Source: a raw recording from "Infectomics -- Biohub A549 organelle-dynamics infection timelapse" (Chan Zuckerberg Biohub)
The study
Live human lung adenocarcinoma A549 cells carrying a fluorescent organelle reporter are imaged in 3D over time on Mantis, a label-free and light-sheet microscope, uninfected or after Zika or dengue virus infection. With this marker, 12 uninfected and 12 dengue fields were filmed.

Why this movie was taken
It is one of the dengue fields (MOI 5, well B4) in a collection made to follow organelles during infection; it was not chosen for what it shows. Top: fluorescence, green = TOMM20 (mitochondria), magenta = mCherry viral infection sensor. From general knowledge, not the record, such sensors are anchored in the endoplasmic reticulum and move into the nucleus once the viral protease cuts them. Bottom: label-free phase of the same field, one plane. 32 frames, 24.9 min apart, 5 to 17.88 h after infection (taking the archive's 'hours post perturbation' as the first frame); 0.168 µm per pixel, field about 141 µm wide. Frames 2, 7-8 and 20 are empty (black). Fluorescence is a projection that may not span the cells' whole depth, at gamma 0.7 and fixed contrast; the brightest parts can saturate. Bleaching, drift and focus are uncorrected. Other fields of this well may show the same cells.

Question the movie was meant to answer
Do sensor signal, mitochondria and cell appearance change over these hours after dengue infection, and if so when and in which cells?

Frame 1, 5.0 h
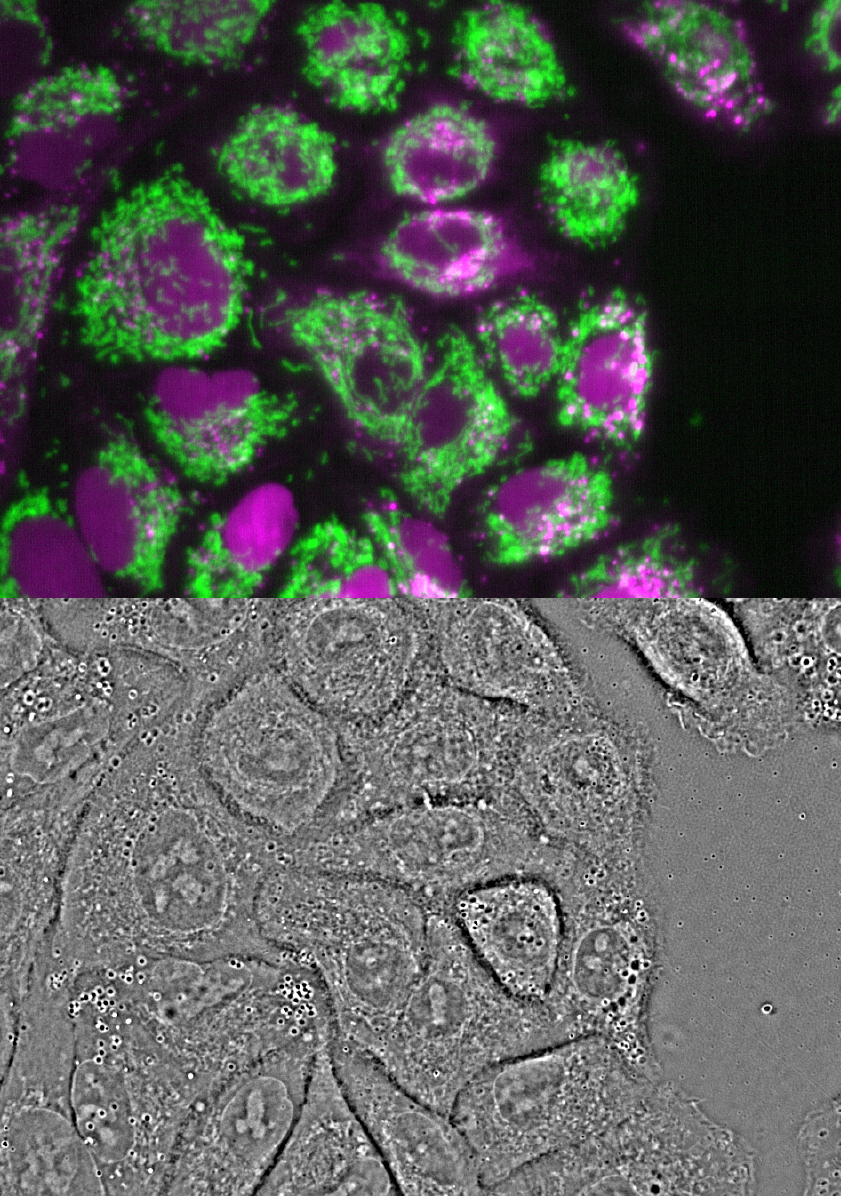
These A549 lung epithelial cells form a flat, cohesive sheet with a free edge, and dengue virus has had about 5 h to enter and begin translating its RNA. TOMM20, part of the import complex of the outer mitochondrial membrane, outlines mitochondria that normally fuse, divide and travel along microtubules. Dengue builds its replication sites on ER membrane, and its NS2B-NS3 protease should release the ER-anchored mCherry sensor to the nucleus. The experiment asks when that happens in each cell, and whether mitochondria and cell shape change with it.

For now the cells look healthy: they are spread and in contact, nuclei have distinct nucleoli, and mitochondria form dense perinuclear networks of short tubules, with longer threads in some cells. One compact cell with a sharp border stands apart in phase, perhaps only less spread.

The sensor already divides the cells into two states. It fills most nuclei, one very strongly. Two neighbours near the top centre instead hold it as a haze around a dimmer nucleus, one with a bright juxtanuclear patch, as expected of intact sensor in the ER. Cells in two uninfected fields of this experiment likewise keep it mostly out of the nucleus, so simple leak is unlikely and most cells here may have cleaved sensor before filming began. That would be early, because a similar ER-anchored reporter began moving at about 8 h in other cells (PMC9640912); a different baseline in this well cannot be excluded. Many cells also carry puncta, possibly lysosomes, where mCherry resists degradation.

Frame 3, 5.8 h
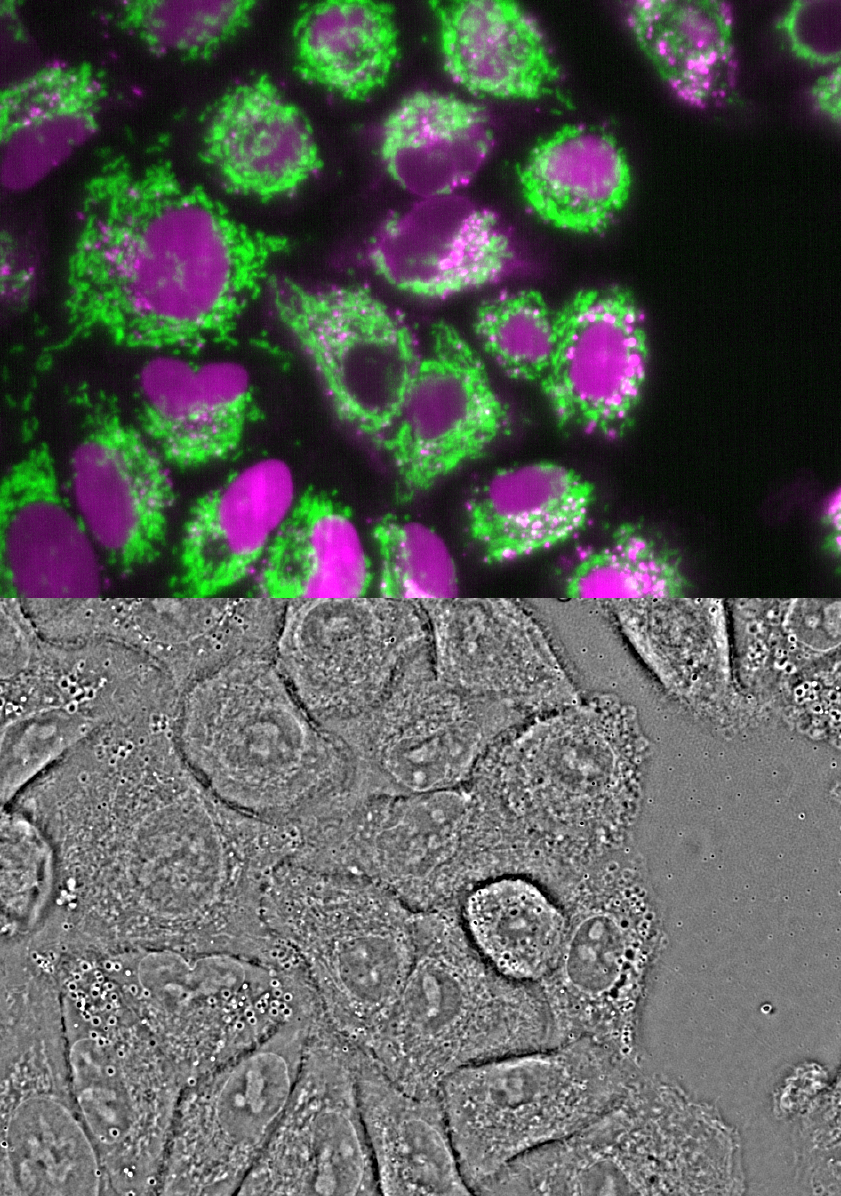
The two top-centre cells have rearranged their organelles around the nucleus. Mitochondria that ringed each nucleus now sit mostly to one side, and in the lower cell the juxtanuclear sensor patch has become a cluster of separate puncta among them. Microtubule motors could gather mitochondria and probable lysosomes near the centrosome within 50 minutes. A different optical depth could contribute, since mitochondria also no longer overlie several other nuclei. Both cells still hold a diffuse sensor haze around a dim nucleus whose signal has not risen, so most of their sensor is probably still on ER membrane.

The optical caution applies to the upper cell at the free edge too. Its nuclear sensor is now much clearer, which could be early cleavage or simply a nucleus no longer covered by mitochondria. Most other sensor-filled nuclei also look somewhat brighter, but TOMM20 brightens too, so this step is no evidence of new cleavage.

The compact cell has drawn in and rounded further, weakening the idea that it is only less spread. Its nucleus and mitochondrial ring persist, so this could be detachment or preparation for division, without clear signs of death. A cell at the left border also looks rounder.

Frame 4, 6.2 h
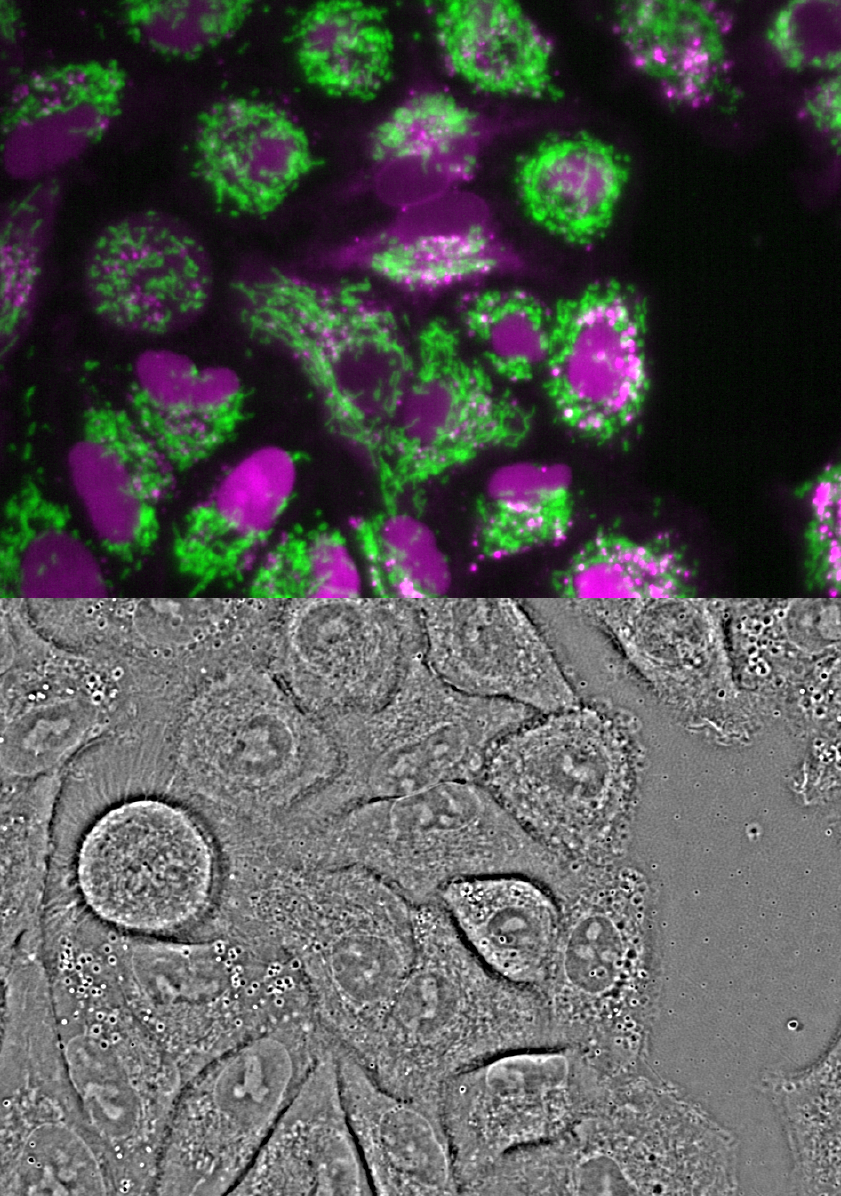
The large cell on the left has very probably entered mitosis. Within one 25-minute interval it rounded into a sphere, leaving fine radial retraction fibres where it had been spread. Its nuclear outline is gone, and the sensor that filled the nucleus is now faint and diffuse across the cell, as expected if the nuclear envelope broke down and soluble mCherry was diluted into the cytoplasm. Its perinuclear mitochondrial network has become short, scattered pieces; in other mitotic cells, CDK1 activates the fission protein DRP1, which helps share mitochondria between daughters. No metaphase plate can be made out, so the stage is uncertain. This loss of nuclear sensor therefore says nothing about dengue.

The compact cell has partly respread into a teardrop, weakening the earlier suggestions of detachment or division. The cell at the left border has also flattened and elongated, whereas one near the lower free edge has become more compact. Other nuclei show no clear sensor rise.

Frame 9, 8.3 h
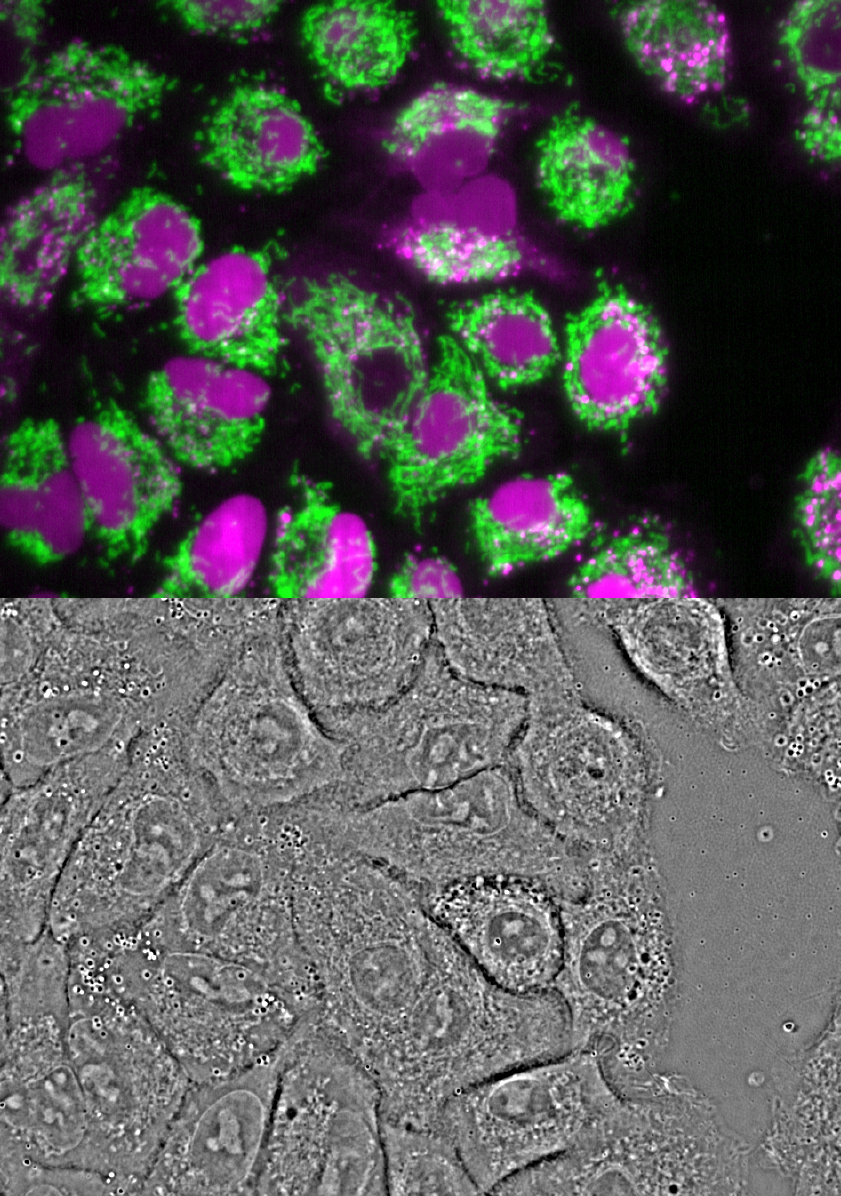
The rounded cell completed mitosis, confirming the earlier reading. By 6.7 h two daughters had separated, one already flattening while its smaller sister stayed round. By 7.1 h both had spread and contained sensor-filled nuclei, and by 8.3 h they have clear nucleoli and dense perinuclear mitochondrial networks. Nuclear envelopes have therefore re-formed and nuclear import has probably re-concentrated the sensor, while the mitochondria have regrown or refused into tubules. The returning nuclear mCherry is not evidence of new cleavage. A cell at the lower left corner also rounded at 7.1 h with scattered mitochondria; a spread cell with a nucleus now lies there, suggesting a second division.

Nuclear sensor has risen in most non-dividing cells. In three sensor-filled neighbours it is about 1.4 to 1.5 times its 6.7 h level, whereas TOMM20 across the field gains only about 9%. The lower top-centre nucleus roughly doubles from a lower start, so this pair may be beginning to release its sensor. Cleavage could cause the shared rise, but so could more expression or a shifted optical depth. The neighbour with long mitochondrial threads keeps a nucleus as dim as those in uninfected fields. The compact cell is flattening with a beaded border, without signs of death.

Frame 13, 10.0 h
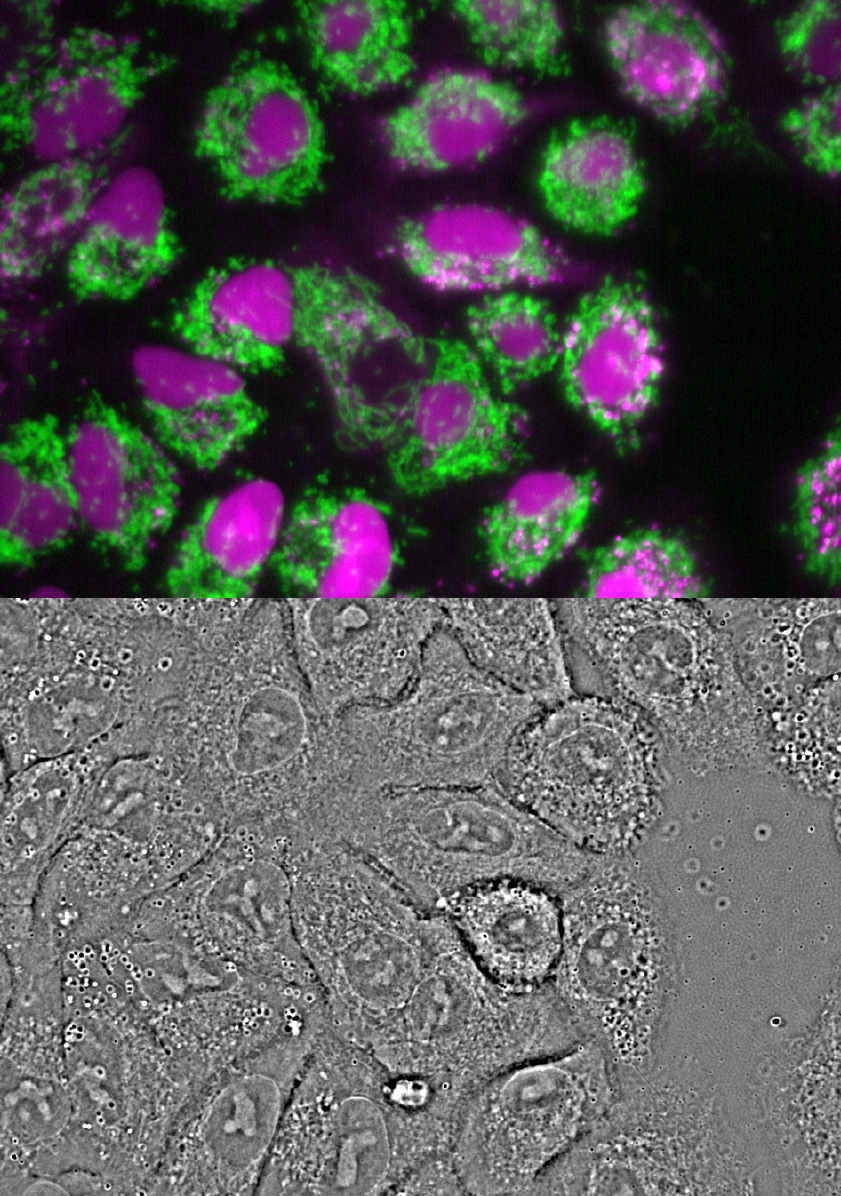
The lower top-centre cell now gives the best evidence so far for sensor cleavage, though not proof. Its nuclear mCherry rises over several successive frames to about 1.6 times its 8.3 h level, while three other sensor-filled nuclei stay level or dip slightly, the neighbour with long mitochondrial threads keeps a dark nucleus and the compact cell's nuclear signal does not rise, so this is not a field-wide brightening. The haze that surrounded the nucleus fades at the same time, as expected if dengue protease is releasing sensor from the ER; rising expression alone would not deplete it. The nucleus also changed from notched to a narrower oval, which could concentrate existing signal. The upper cell's nucleus brightens as well. Its mitochondria again surround the nucleus, so the one-sided clustering is reversible and not by itself a sign of infection.

At the free edge, the upper-right cell spreads into the gap and meets the sheet. Its sensor-filled nucleus becomes clear, perhaps only through flattening. The adjoining edge cell instead contracts and gains a granular, beaded margin, while the compact cell draws in again rather than continuing to flatten. Both keep nuclei and perinuclear mitochondria, favouring changing adhesion or contractility over death. The long-thread network persists.

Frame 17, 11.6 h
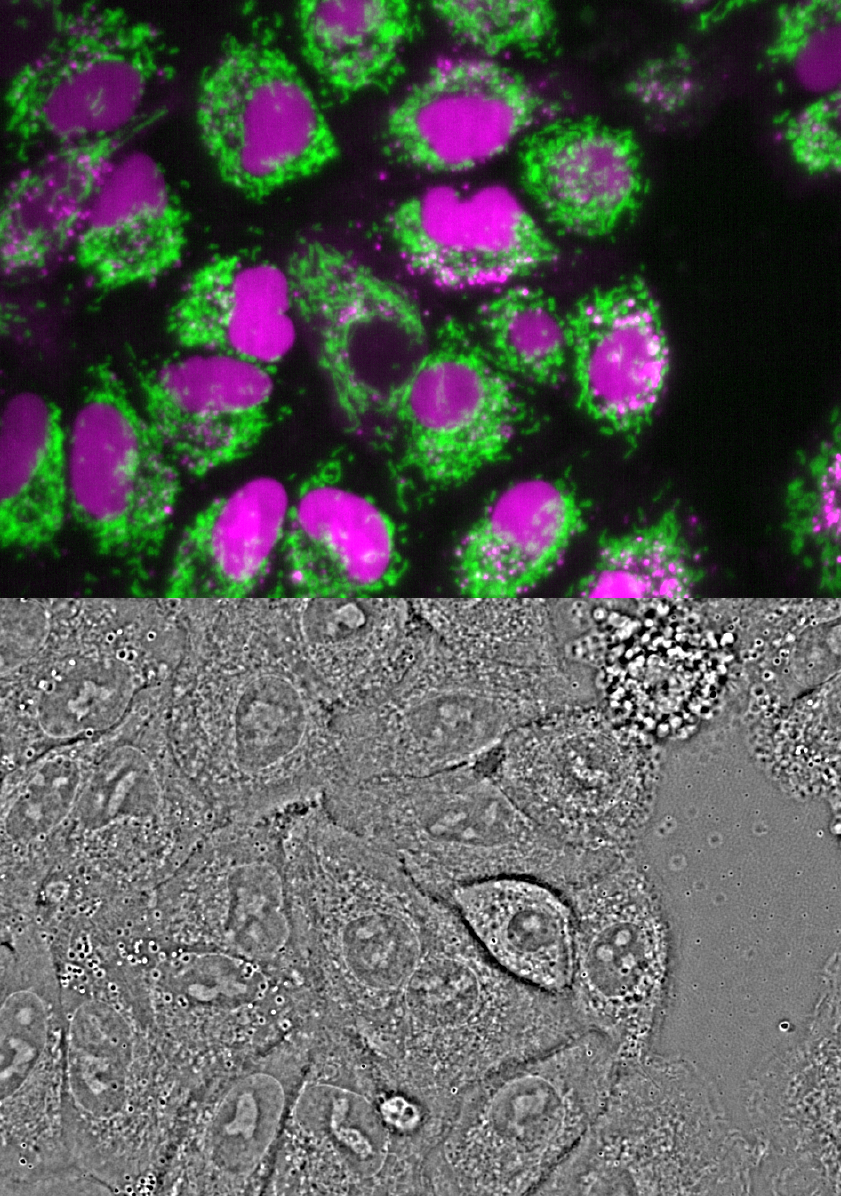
One cell at the upper free edge has probably died. At 10.4 h it is still spread with an intact nucleus; by 10.8 h it has collapsed into a blebbing ball, and by 11.6 h it is a cluster of large blebs with little TOMM20 or nuclear sensor signal. Caspase-driven actomyosin contraction in apoptosis would produce this, although no death marker confirms it. The dim fluorescence could mean leakage or a cell rounded beyond the imaged depth. A single death cannot be assigned to dengue. Its granular neighbour does not follow but respreads, and the compact cell elongates with a smoother border, so contraction alone is reversible.

Both top-centre nuclei gain much more sensor, reaching about 1.4 and 1.7 times their 10.0 h levels, and the haze around them has largely gone. The nucleus just left of the long-thread cell, belonging to a daughter of the earlier division, brightens only as much as its neighbours, by about a fifth, so it shows no selective accumulation; the long-thread cell's own nucleus stays dark. The lower top-centre nucleus is now broader and lobed, weakening compaction as the cause of its brightening. With the haze lost, this favours movement of cleaved sensor from ER to nucleus over rising expression alone. The left nucleus also becomes indented, possibly through cytoskeletal force. Mitochondria remain tubular in these cells, so sensor accumulation brings no obvious network collapse.

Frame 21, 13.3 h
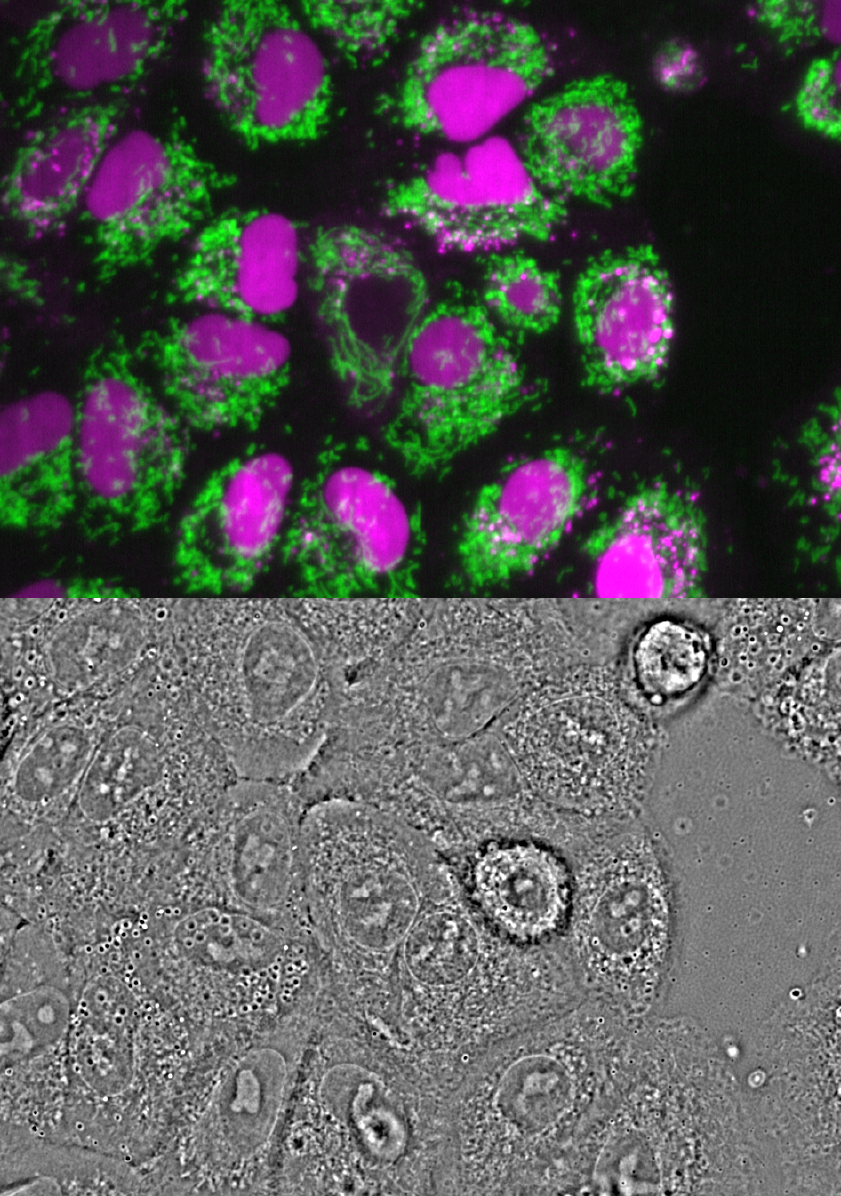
The compact cell begins a stronger contraction than before: its smooth lens-shaped border becomes beaded by 12.1 h, and by 13.3 h it is a small blebbing ball, with its mitochondria in a tight ring and a smaller sensor-filled nucleus. Actomyosin contraction and lost adhesion probably drive this. The persistent nucleus and nucleolus argue against mitosis; early apoptosis is possible, but this cell has respread before.

The collapsed edge cell stays blebbed until 12.5 h, then appears as a condensed round remnant. Its failure to respread strengthens the death reading.

The top-centre cells have the strongest sensor in the centre of the sheet. The lower nucleus is now too close to saturation to show much more accumulation, but the upper one is still gaining, by about 14% since 11.6 h while other filled nuclei stay level or dim slightly. It now sits beside its mitochondria, so part of its clarity comes from repositioning. The long-thread cell's nucleus stays dark and its mitochondria remain filamentous. The remaining nuclei, most of them already filled, show no further common rise, and no network collapses, so any new cleavage is confined to this pair.

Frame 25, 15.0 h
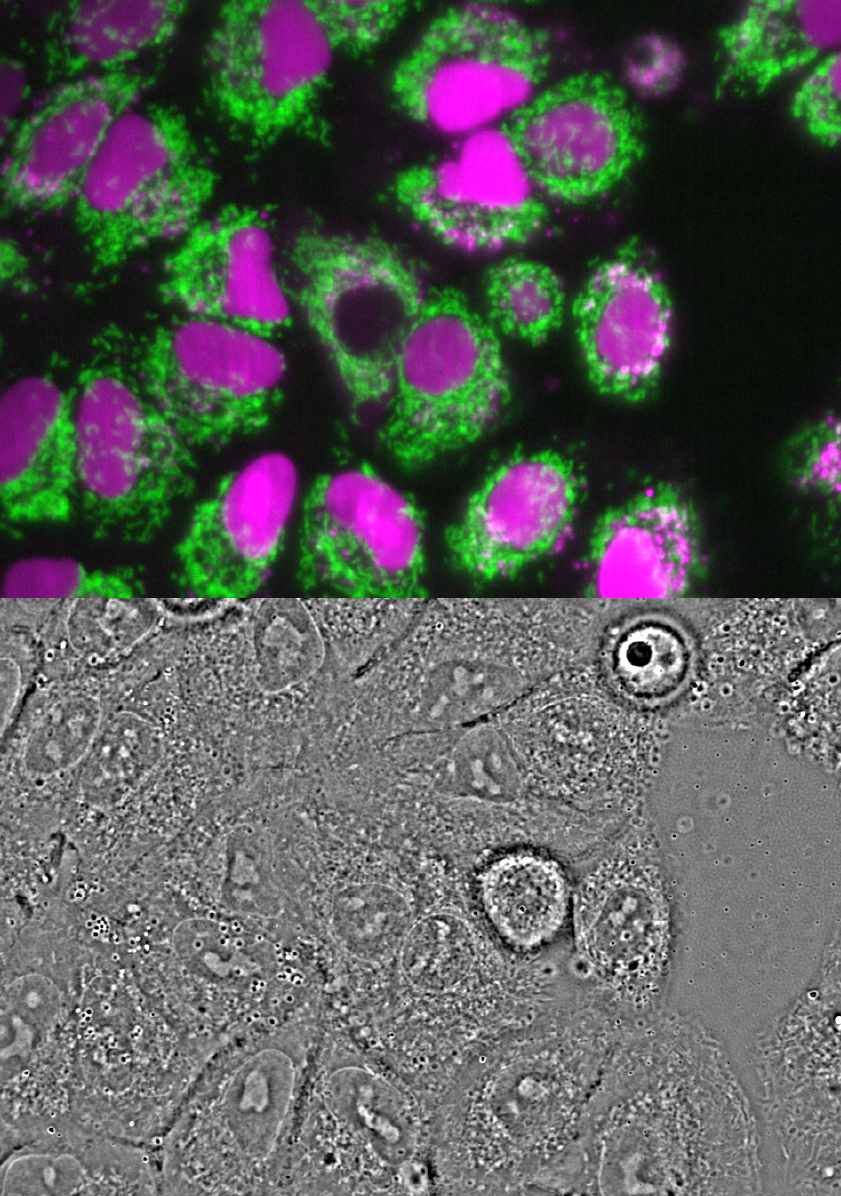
The compact cell stays rounded through this whole interval, so this contraction is more sustained than its earlier ones. Its border loses some of its beading by 15.0 h, suggesting less blebbing, and a dense shell of TOMM20-positive mitochondria remains. That argues against complete collapse, although early death remains possible. Its nuclear sensor is faint and overlain by mitochondria at 13.7 and 14.6 h but clearer at 14.1 and 15.0 h. This alternation is too quick for loss and regain of the sensor and fits a rounded cell viewed at changing optical depth. The dead edge cell becomes a smooth sphere with one large vacuole by 13.7 h, probably degenerating further.

The lower top-centre nucleus draws its side lobe into a compact heart shape. It looks brighter at 14.1 and 15.0 h, but so do most other nuclei in those frames, so this adds no new evidence for cleavage. The nucleus beside the long-thread cell narrows at one end; threads overlapping it at 13.7 h suggest that the neighbours overlap and may press on it.

The long-thread cell still excludes sensor from its nucleus. Its mitochondria look denser and less thread-like at 15.0 h, but mitochondria also leave the view over neighbouring nuclei and TOMM20 detail blurs across the field, so optical depth explains this better than fragmentation.

